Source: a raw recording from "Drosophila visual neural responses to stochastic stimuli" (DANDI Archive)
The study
The authors image neurons of the motion-detection circuit in the optic lobe of living fruit flies during visual stimulation. They alter ion channel expression in single cell types to ask how the timing of excitatory and inhibitory inputs to the direction-selective T4 and T5 cells affects speed tuning.

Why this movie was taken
It is one recording of many, not chosen for what it shows, and may be uneventful. It comes from a female control fly with no manipulation listed; others in the set have slowpoke RNAi in Mi1. Mi1 neurons, medulla inputs that excite T4, carry GCaMP6f (brighter when calcium rises). Two-photon imaging, 930 nm; one grey fluorescence panel. The session used visual stimuli, but what was shown during this clip is not stored. The 195 frames cover 0 to 59.69 s, about 0.31 s apart; each averages 4 raw frames, so faster changes are blurred. Times assume 13 Hz (a header says 3 Hz, taken to be an error). Frames appear already motion-corrected: black margins and jumps are possible, and 32 raw frames shifted by over 8 px were moved back. Smoothing 1 px; fixed contrast; no bleaching correction. Horizontal stripes or uniform flicker are probably stray stimulus light. Scale not recorded; orientation may be rotated or mirrored.

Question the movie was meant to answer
Does Mi1 calcium fluorescence change during the clip in this control fly, and if so where and when?

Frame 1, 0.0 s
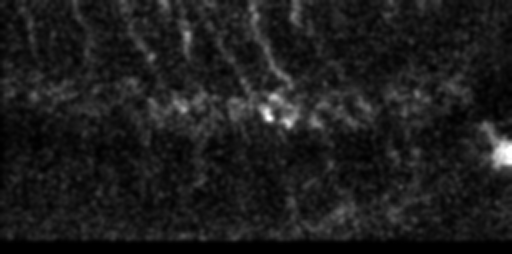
Mi1 neurons repeat once per visual column in the fly medulla, each sending a slender neurite across the layers with arbors in M1, M5 and M9/10. From other work, light makes photoreceptors release histamine, which hyperpolarises L1. L1 then releases less glutamate, relieving inhibition of Mi1, with GABA from other cells also shaping this sign inversion (PMC6845231), so Mi1 depolarises to brightening. Its cholinergic terminals in M10 excite T4 dendrites, where the timing of this input relative to others helps set direction and speed tuning. The wider study alters Mi1's slowpoke calcium-activated potassium channels; this control keeps them intact, so any calcium signals here would belong to the unmanipulated state.

In this plane, several roughly parallel Mi1 neurites converge on a band of knotted arbors, with fainter processes and a weak second layer of signal beyond it. Mi1 ends in M9/10, so a band with more Mi1 tissue on its far side is more likely M5, with M1 not excluded. GCaMP6f is brightest in a small cluster of varicosities near the end of one well-defined neurite, and dim along the rest of the band. That could mean higher calcium in one column, or simply more indicator or better focus there. The intense body at the tissue edge may be a soma or large neurite, but its identity is unclear. With no earlier baseline, activity cannot yet be judged.

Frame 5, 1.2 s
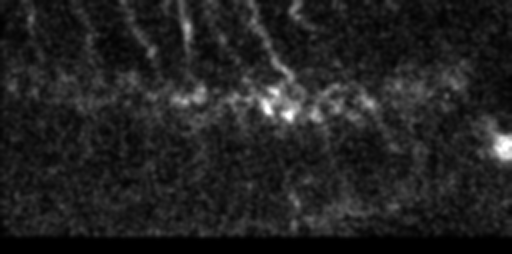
Mi1 GCaMP6f fluorescence rises across several columns in the first second, making this an early candidate for a shared calcium increase. By 0.9 s the bright cluster is nearly half again as bright as at the start and fills into a complete ring, and arbors of neighbouring columns gain roughly a third to a half. The edge body dims by about a fifth over the same time, so the rise is not a general gain in light. At 1.2 s the cluster is slightly weaker and separates into knots, but it and its neighbours remain well above their starting level.

The well-defined neurite curves into this cluster, so the knots are probably boutons of one Mi1 arbor in a single column. The cluster outshines its neighbours in every frame, which may reflect tonic calcium, indicator content or focus as well as the rise.

Refocusing is a strong alternative. Neighbouring neurites sharpen while others fade, and stretches of fine process beyond the band come and go, as they would if the brain drifted slightly through the focal plane. Those processes continuing past the band keep M5 more likely than terminal M9/10, with M1 possible.

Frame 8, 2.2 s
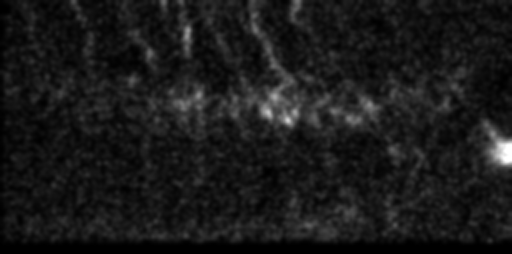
Mi1 GCaMP6f fluorescence falls across the arbor layer, though this cannot yet be read as a calcium decline. The brightest boutons stay strong to about 1.5 s, then dim by about a third by 2.2 s, as do their parent neurite and much of the neighbouring band. A shared drop in Mi1 calcium, as could follow light decrement, would look like this at GCaMP6f's decay speed. But fine processes also appear and vanish and the tissue keeps shifting, so brain movement out of focus is at least as likely. The bright body at the tissue edge stays intense, but its centre is probably saturated and makes a poor reference.

As the tissue moves, the well-defined neurite can be seen bending back into the bouton cluster, strengthening the single-arbor reading. Thin processes briefly leave the band toward a faint, deeper layer of signal. Since Mi1 continues past M5 but ends in M9/10, this adds support for M5, with M1 still possible.

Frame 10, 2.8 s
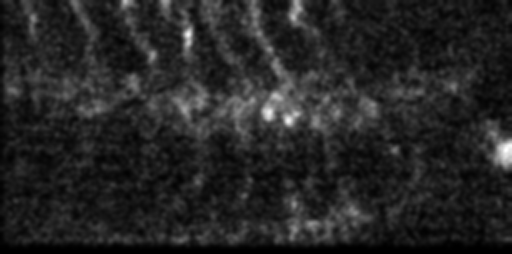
Mi1 GCaMP6f fluorescence recovers across many columns at once, mostly in the last 0.3 s, just after the faint horizontal stripes of stray stimulus light appear at 2.5 s. By 2.8 s several parallel neurites, the arbor band and patches of the deeper layer are all brighter, and two boutons of the prominent arbor stand out strongly. The stripes suggest that the projected stimulus has just changed, so a shared calcium response is plausible: brightening over a wide field would depolarise many Mi1 cells together, and GCaMP6f can rise this fast.

Other causes remain strong. The tissue between the layers brightens too, so some of the gain may be added light rather than Mi1 signal. The main neurite blurs at 2.5 s and sharpens again at 2.8 s, its hooked link to the boutons becomes harder to follow, and the bright edge body loses its distinct process, all signs of a shifted plane.

Short process segments now lie between the band and the deeper patches, modestly supporting M5 above M9/10.

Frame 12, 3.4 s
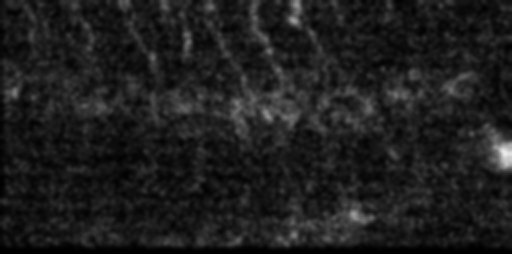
Mi1 GCaMP6f falls again over these 0.6 s, so the brightening at 2.8 s did not last even though the stray stimulus stripes persist. The two prominent boutons weaken by 3.1 s and nearly merge into the surrounding arbor by 3.4 s, at little more than half their brightness at 2.8 s, while the main neurite and much of the band dim too. Calcium clearing after a brief shared rise could produce this, since GCaMP6f decays over a few hundred milliseconds, and a changed stimulus could also lower Mi1 calcium.

The anatomy shows that the plane also moved. The neighbouring neurite, barely traceable at 3.1 s, sharpens at 3.4 s and can be followed into the arbor beside the main one, and a curled process appears farther along the band. Fading calcium would not reveal new processes, so refocusing explains at least part of the loss. A mixture is possible, but no calcium event can be isolated.

Another neurite now seems to run through the band, and a compact deeper patch persists, again favouring M5 over M9/10.

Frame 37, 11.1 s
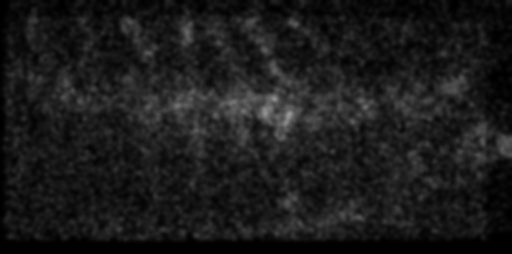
Mi1 band arbors stay dim while the stimulus stripes last and recover after they disappear, so the stimulus may be involved even though brain movement is obvious. From 4.6 to 7.7 s the main cluster holds at about a third of its early peak, while the deeper arbors become clearer. The stripes fade around 6.8 s. At 6.8–7.1 s arbors on the edge-body side brighten alone, and at 7.4 s an oblique process can be followed from them toward the deep layer. From 8.0 s the main cluster climbs, more than doubling by 9.8 s as several parallel neurites sharpen.

A stimulus-linked calcium rise is plausible. However, the brain shifts hard at 8.0–8.6 s, when blank margins enter and nearly everything blurs, and the deep layer fades as the band recovers. Calcium alone would not exchange one layer for another in the same cells, so refocusing must contribute. By 11.1 s the neurites blur again, though the boutons stay visible, and the edge body dims sharply because shifted frames with blank margins enter the average.

The cluster's return suggests that its prominence is partly lasting, from indicator content or tonic calcium. The descending process and deeper arbors strengthen M5 above M9/10.

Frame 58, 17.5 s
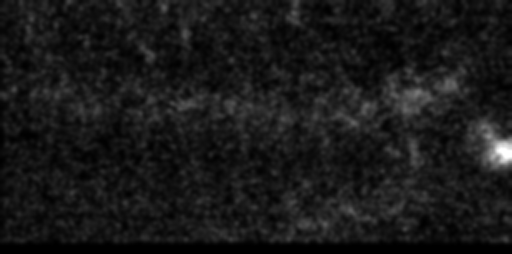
Mi1 arbors of the main cluster lose about half their fluorescence between 12.6 and 13.5 s, as the faint stimulus stripes return, and stay dim while the stripes last. At 12.3 s several neurites sharpen with the bouton cluster; by 13.2 s the cluster has dimmed and it has not returned by 17.5 s. This is the second time that the band dims with the stripes, so a fall in Mi1 calcium driven by the stimulus is plausible, at a pace that suits GCaMP6f decay.

Movement is mixed in. A neighbouring neurite becomes clear as far as the band at 13.2 s while the cluster fades, which a shared calcium fall would not do, and at 14.2 s the main neurite is still faintly traceable without its boutons. A patch near the band's edge-body end strengthens around 16.6 s and persists at 17.5 s. Locally raised calcium in a few columns could do this, but a tilted shift of the tissue is more likely, because deeper arbors also sharpen at 15.4–16.6 s.

A curved process between band and deeper layer at 15.4 s again fits M5 above M9/10. The edge body's quick recovery from its dimming at 11.1 s supports a blank-margin cause.

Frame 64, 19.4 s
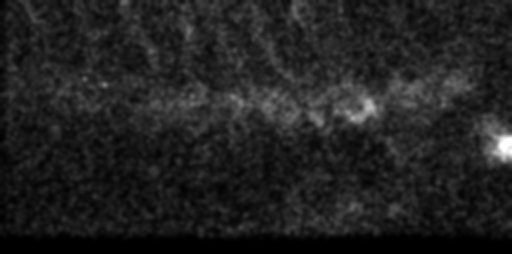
Mi1 arbors in the columns nearest the edge body brighten from about 18.2 s, soon after the stimulus stripes vanish near 17.5–17.8 s. This is not the original bright cluster but the next arbor toward the edge body: its boutons gain about three quarters by 18.5 s and have doubled by 19.4 s, and the patch beside it gains about 40% by 18.5 s. The original cluster's column is still dim at 18.5 s and recovers only partly by 19.4 s. For the second time the band has brightened after the stripes end, so a stimulus-linked calcium rise is possible, reaching different columns at different times.

Focus clearly contributes. The edge body brightens by a third at 18.5 s and regains its distinct extension, and thin processes sharpen with the boutons. By 19.1 s those deeper processes are lost, yet several incoming neurites are at their clearest. A shared calcium rise would not swap one set of processes for another, whereas tilted tissue drifting through focus would. By 19.4 s the neurites and edge extension blur, while the neighbouring boutons persist as a partial ring.

At 18.5 s two processes leave the band separately toward the deeper layer, probably neurites of two columns, which again fits M5 better than terminal M9/10.

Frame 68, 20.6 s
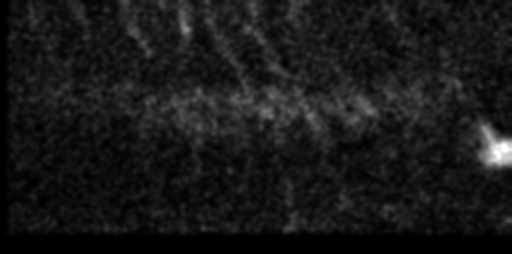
Mi1 boutons of the arbor on the edge-body side of the original cluster lose their prominence over this second, but the change tracks movement of the brain through focus more closely than any clear calcium event. Its bright knots are strong at 19.7 s, weaken slightly by 20.0 s and have lost nearly 30% by 20.6 s, a pace that would also suit GCaMP6f decay after local calcium clears. The original cluster's column changes little, so any decline is local. Over the same period several incoming neurites sharpen until two can be followed to the band, and the edge body's extension resolves into a thin process by 20.6 s. Boutons could lose calcium while neurites did not, but that alone would not bring the extension into focus.

A process slants away below the dimming boutons at 19.7–20.0 s and then disappears, while a different short segment stands out deeper at 20.6 s. These fit neurites continuing past M5 (or M1). The main neurite now seems to line up with a process crossing the band beside its usual cluster, so its link to those boutons is less secure.

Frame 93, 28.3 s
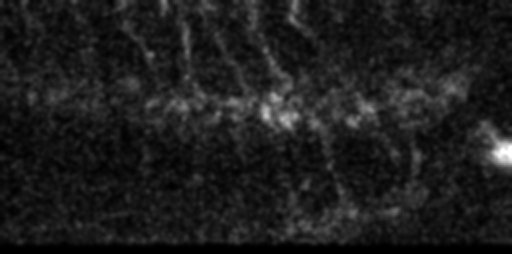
Mi1 arbors pass through another cycle of brightening and dimming that follows the stimulus stripes, ending with a joint rise by 28.3 s. The main cluster strengthens by 21.5 s and is still bright at 23.1 s, just after the stripes return near 22.5 s. It then loses over a third by 24.3 s, and neurites, cluster and the patch toward the edge body are all weak at 25.8–27.1 s. When the stripes stop at 27.7 s the cluster climbs at once, nearly doubling by 28.3 s, while the edge body and its extension change little. A calcium change tied to the stimulus is therefore plausible.

Refocusing can still explain part of it. Fine descending processes sharpen as the band brightens, blank margins cut into the tissue at 21.8 s, and at 24.6 s the cluster faded as a deeper arbor grew clear.

The same two-knot cluster is bright at 23.1 and 28.3 s, supporting lasting local prominence. A neurite again reaches it, restoring the link I doubted at 20.6 s.

By 28.3 s a thin process can be followed from the band into the deeper arbors, with another beside it. The band is therefore probably M5 and the deeper layer M9/10, where Mi1 would contact T4; M1 above M5 remains possible.

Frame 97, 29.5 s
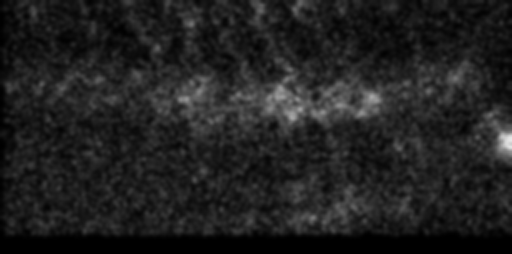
Mi1 boutons hold most of their brightness through this stripe-free stretch, so the rise that began when the stimulus stripes ended has not reversed. The main cluster is strongest at 28.6 s and only about a tenth weaker by 29.2 s, while several incoming neurites stay traceable. That small dip is no evidence of calcium clearance. The descending process also breaks up within 0.3 s while the boutons stay bright, and another segment then appears deeper, below the cluster. That selective exchange indicates that the plane was already shifting.

By 29.5 s the neurites and knots smear together and a blank margin enters at one side, so brain movement within the averaged frame probably explains this loss of detail. The tissue between the layers brightens as much as the band does, so the broad glow is not evidence of new activity.

The neighbouring arbor toward the edge body forms a partial ring at 28.6–29.2 s, resembling the main cluster. These are probably Mi1 arbors of separate columns, so the cluster's prominence is one of degree.

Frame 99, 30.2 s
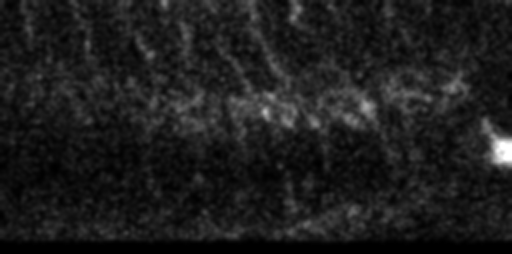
Mi1 arbors come back into focus as the brain settles, with no sign of a calcium rise. Between 29.5 and 30.2 s the smeared glow breaks up into separate neurites and knots, while the space beneath the band darkens. Signal is being resolved into fine processes rather than rising across the cells, as a shared calcium increase would require. The edge body's blurred extension also sharpens into a thin process, which supports movement as the cause of the smear at 29.5 s.

The main cluster keeps a bright knot but does not regain its strength of 28.3–28.6 s. Lower calcium since then is possible, though a slightly different plane would do the same.

With the tissue steadier, two slanted neurites reach the band at or beside the main cluster. The neighbouring ring and a branched arbor toward the edge body now look like distinct units, probably neighbouring columns. Several thin processes also leave the band's deep side, and a short segment lies just above the deeper layer, again fitting M5 over M9/10.

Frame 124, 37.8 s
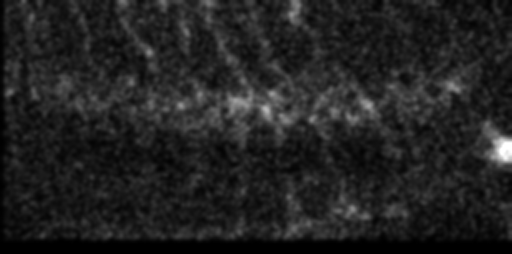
Mi1 neurons share a brightening from about 30.8 to 32.6 s, the strongest calcium candidate so far, and lose it once the stimulus stripes return. The two slanted neurites already visible at 30.2 s brighten along with their neighbours, the main cluster, which gains about half by 31.1 s, and arbors several columns away, while the edge body does not brighten. However, the cluster changes from a ring to separate knots and fine descending processes sharpen by 32.6 s, so the plane was not fixed.

The stripes reappear at 32.6 s and the cluster halves by 33.8 s, the fourth such fall at stripe onset. Falling Mi1 calcium is therefore plausible, but the edge body dims too and a bent neurite toward it sharpens as the boutons fade, so refocusing contributes. The arbors stay weak through 37.2 s. They recover from 37.5–37.8 s as the stripes end, with the edge body brightening again, so stimulus and focus cannot be separated there.

The main neurite's hook into the cluster is clear again at 31.4–32.6 s, supporting their connection. At 37.8 s its neighbour instead reaches a brightened patch beside the cluster, probably the next column's arbor.

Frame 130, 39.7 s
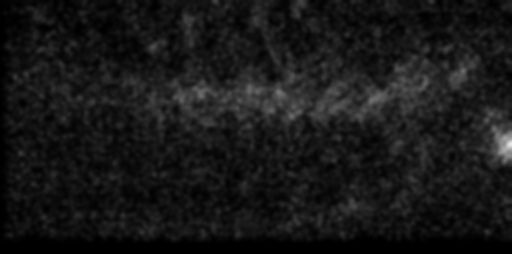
Mi1 arbors in several neighbouring columns brighten together by 38.2–38.5 s, as they have after earlier stripe periods ended, so a shared calcium rise linked to the stimulus is possible. It is weakly supported on its own, because the edge body had just brightened too, neurites and deep arbors gain at 38.2 s, and focus improves at the same moment: the diffuse band resolves into separate rings of boutons. At 38.8 s the arbors and the edge body dim together, which points to movement rather than calcium clearing. By 39.1 s the edge body and the arbors nearest it recover fully, but the main cluster does not, so the plane has probably tilted. By 39.7 s the boutons smear into a streaked glow and most neurites are lost, so the final dimming says little about Mi1 activity.

The sharp view at 38.5 s is more informative about anatomy. One neurite slants into the band, meets a bright knot in an arbor beside the main cluster, and appears to continue toward the deeper layer. This is the best evidence so far that Mi1 passes through this band, supporting M5 over terminal M9/10, though M1 remains possible. The row of rings probably represents one Mi1 arbor per column.

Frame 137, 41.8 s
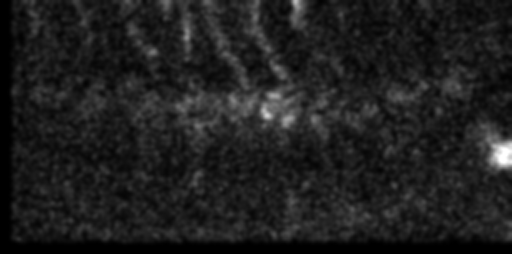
Mi1 arbors change in opposite directions along the row of columns, which speaks against a shared calcium rise and fits a tilted brain moving through focus. As the smear clears by 40.0 s, a chain of arbors resolves, with bouton rings extending toward the edge body, and its knots stand out most at 40.3 s. The arbors nearer the edge body then blur and fade by 41.2 s and recover only faintly by 41.8 s, while the main cluster strengthens into bright knots and its two slanted neurites become clear.

A local calcium rise in one or two Mi1 cells could contribute, since the edge body is about equally bright at 40.6 and 41.8 s. However, a large displacement intervenes at 41.5 s, when a blank margin cuts through that body, so the two views may not share a plane.

At 40.3 s a process leaves an arbor on the edge-body side and slants deeper, adding a column in which Mi1 seems to continue past the band, as expected at M5.

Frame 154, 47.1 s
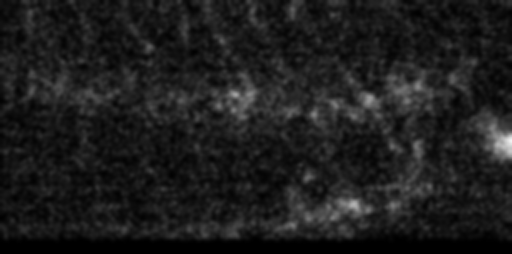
Mi1's deeper arbors become the strongest part of the array while its band arbors and incoming neurites fade, starting as the stimulus stripes return near 42.8 s. The main cluster loses about 40% between 42.5 and 43.7 s, the fifth fall at stripe onset, and stays dim through 47.1 s. The deep layer is nearly absent at 41.8 s, emerges by 44.3 s and resolves into bright knots at 46.2–47.1 s, with the edge body steady after a displacement at 42.8 s. Opposite calcium changes in the two layers are possible, and would matter if the deep one is M9/10, where Mi1 drives T4. More simply, a tilted brain moves with the stimulus and carries deeper tissue into focus, since calcium alone would not swap fading neurites for newly visible processes.

The cluster disappears by 43.7 s while its neighbour's neurite can still be followed into the band. By 47.1 s an arbor about one column away is brighter instead, again weakening the idea of lasting prominence in one column.

On the edge-body side, a process slants through a bright knot in the band and another curves down to the deep layer at 47.1 s. This is the clearest bridge so far, and fits M5 above M9/10, though M1 above M5 remains possible.

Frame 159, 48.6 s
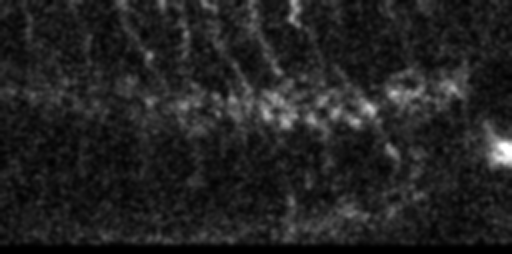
Mi1's incoming neurites and band arbors return across many columns between 48.0 and 48.6 s, right after the stimulus stripes disappear near 47.7 s. The neurites are faint and the band diffuse at 48.0 s. By 48.3 s neurites and separate bouton knots resolve together, and by 48.6 s the main cluster has doubled from its level at 47.1 s. Band brightening after the stripes has now recurred in every cycle, so a stimulus-linked rise in Mi1 calcium is plausible here. But by 48.6 s the edge body is brighter than at 47.1 s and regains its pointed extension, and the deep arbors are weaker than at 47.1 s. Since cell-wide depolarisation would probably raise calcium in both sets of arbors, their exchange favours movement for at least part of the change.

The beaded process curving into the deep layer is clearest at 47.4 s, before the displacement at 47.7 s. By 48.6 s another neurite can be followed slanting into a bright knot in the band and apparently continuing to a swelling beneath it. Both support Mi1 passing through M5 toward M9/10, although M1 remains possible. Bouton rings now stand out in several columns, so prominence is not confined to one.

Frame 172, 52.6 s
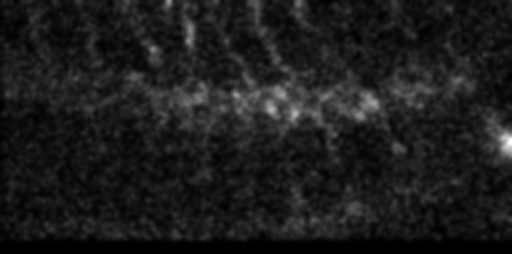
Mi1 band arbors stay bright across several columns for this whole interval, which contains no stimulus stripes, though prominence moves between columns. At 49.2 s the arbors nearest the edge body are strongest, but by 49.8 s they have lost a third while the main cluster remains prominent. Mi1 responds to a small patch of visual space in other work, so independent column signals are possible, though tilted tissue moving through focus would look similar.

The main cluster peaks around 51.4 s and dips with much of the band at 52.0 s, but largely recovers by 52.3 s before weakening at 52.6 s. Such a brief dip suits movement better than calcium clearance; one incoming neurite stays bright and the descending processes change through it. The edge body's later loss at 52.3–52.6 s partly reflects its shift out of view. Taken as a whole, sustained fluorescence while the stripes are absent fits raised Mi1 calcium or a plane that stays favourable, and these frames cannot decide.

At 50.5 s a neurite slants into the ring beside the main cluster, and a process leaves its deep side. A second process descends between the rings, still traceable at 52.6 s. Both strengthen M5 over M9/10, leaving M1 possible.

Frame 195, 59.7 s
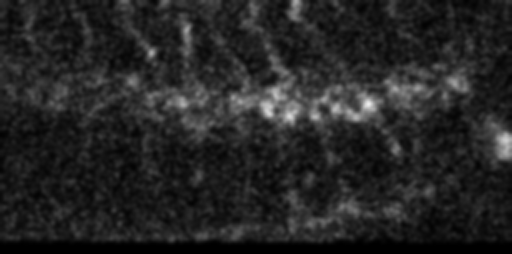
Mi1 neurons repeat the same cycle once more and end the clip with one of its best candidates for a shared calcium rise. The stimulus stripes return near 52.9 s, band arbors fade by 53.8 s and are weakest at 56.3–57.2 s, when the incoming neurites are faint too. As the stripes end, around 57.8 s, the main cluster nearly doubles within a third of a second and has more than doubled by 58.2 s, with bouton rings brightening in several neighbouring columns and little change in the edge body. They stay bright to 59.7 s as the deep arbors strengthen modestly as well. At 48.6 s these layers exchanged prominence; their joint brightening now is closer to what cell-wide depolarisation would produce.

However, rings and descending processes also sharpen from 57.8 s, and the clip ends before any decay. The stripes give timing but not what the fly saw, so a response to light increment, another stimulus effect, or a brain movement locked to the stimulus cannot be told apart.

At 55.1 s one neurite slants into a bright knot on the edge-body side of the main cluster, and an aligned process emerges below. This is the clearest passage through the band, supporting M5 above M9/10, with M1 still possible.

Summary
Mi1 neurons carry brightness signals through the medulla, one cell per visual column. From other work, L1 inhibits Mi1 largely through glutamate; light reduces that inhibition, so Mi1 depolarises, calcium enters and its M9/10 terminals excite T4. Here parallel neurites enter a row of bouton-bearing arbors, probably M5, and thin processes continue toward a fainter layer, probably M9/10 (clearest at 28.3, 47.1 and 55.1 s). The band has Mi1 tissue on both sides, so it is not terminal M9/10; M1 remains possible.

GCaMP6f in the band rose and fell with a period of about 10 s, in step with faint stripes that probably come from stimulus light. The stripes appeared for about 5 s at a time, from 2.5, 12.6, 22.5, 32.6, 42.8 and 52.9 s. The main cluster fell within one to two seconds of each onset and recovered after each end, being about 45% brighter without stripes. Three neighbouring arbors gained 17–28%, the edge body about 11% and the tissue between layers nothing, while the deep layer lost about 12%. Large brain shifts also occurred, mostly in stripe-free periods.

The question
Yes, Mi1 fluorescence changes, mainly in the central band arbors, and its rhythm follows the stripes, so it is probably linked to the stimulus. Whether calcium causes it is less certain. Calcium is favoured because neither the edge body nor the tissue between layers shows a clear rhythm of its own. Movement locked to the stimulus is the rival, because band and deep arbors often change in opposite directions (41.8–48.6 s) and fine processes come and go. The best single candidates are 0.9, 30.8–32.6 and 57.8–59.7 s, when several columns brighten without matching brightening of the edge body; 28.3 s is close behind. The stripes show timing but not luminance, so these rises cannot be called responses to light increment. Other controls vary widely: one brightened almost ninefold across its array several times in a minute, another stayed within a few per cent. One control says nothing about slowpoke.

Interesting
Mi1 arbors in the band often form rings around dark centres (0.9, 38.5, 59.7 s). Each may surround unlabelled partners, perhaps L1 terminals if this is M5. I am fairly sure of the rings and unsure of the partners. Labelling L1 and layer markers, or matching electron microscopy reconstructions, would test this.

The rhythm is strongest in one column and absent or slightly reversed at the end of the band away from the edge body. Columns may see different parts of the stimulus, or the tissue may tilt with each cycle. I am confident of the rhythm and its rough timing, but have low confidence in a column difference in physiology. The stored stimulus times, a calcium-insensitive red marker and receptive-field mapping would separate these.

Band and deep arbors tend to alternate, yet brighten together by 59.7 s. Mi1 calcium might differ between input and output layers, which would matter for T4 drive, although focus explains the exchange more simply. Confidence is low. Simultaneous imaging of both layers with a red reference during timed flashes would test it.

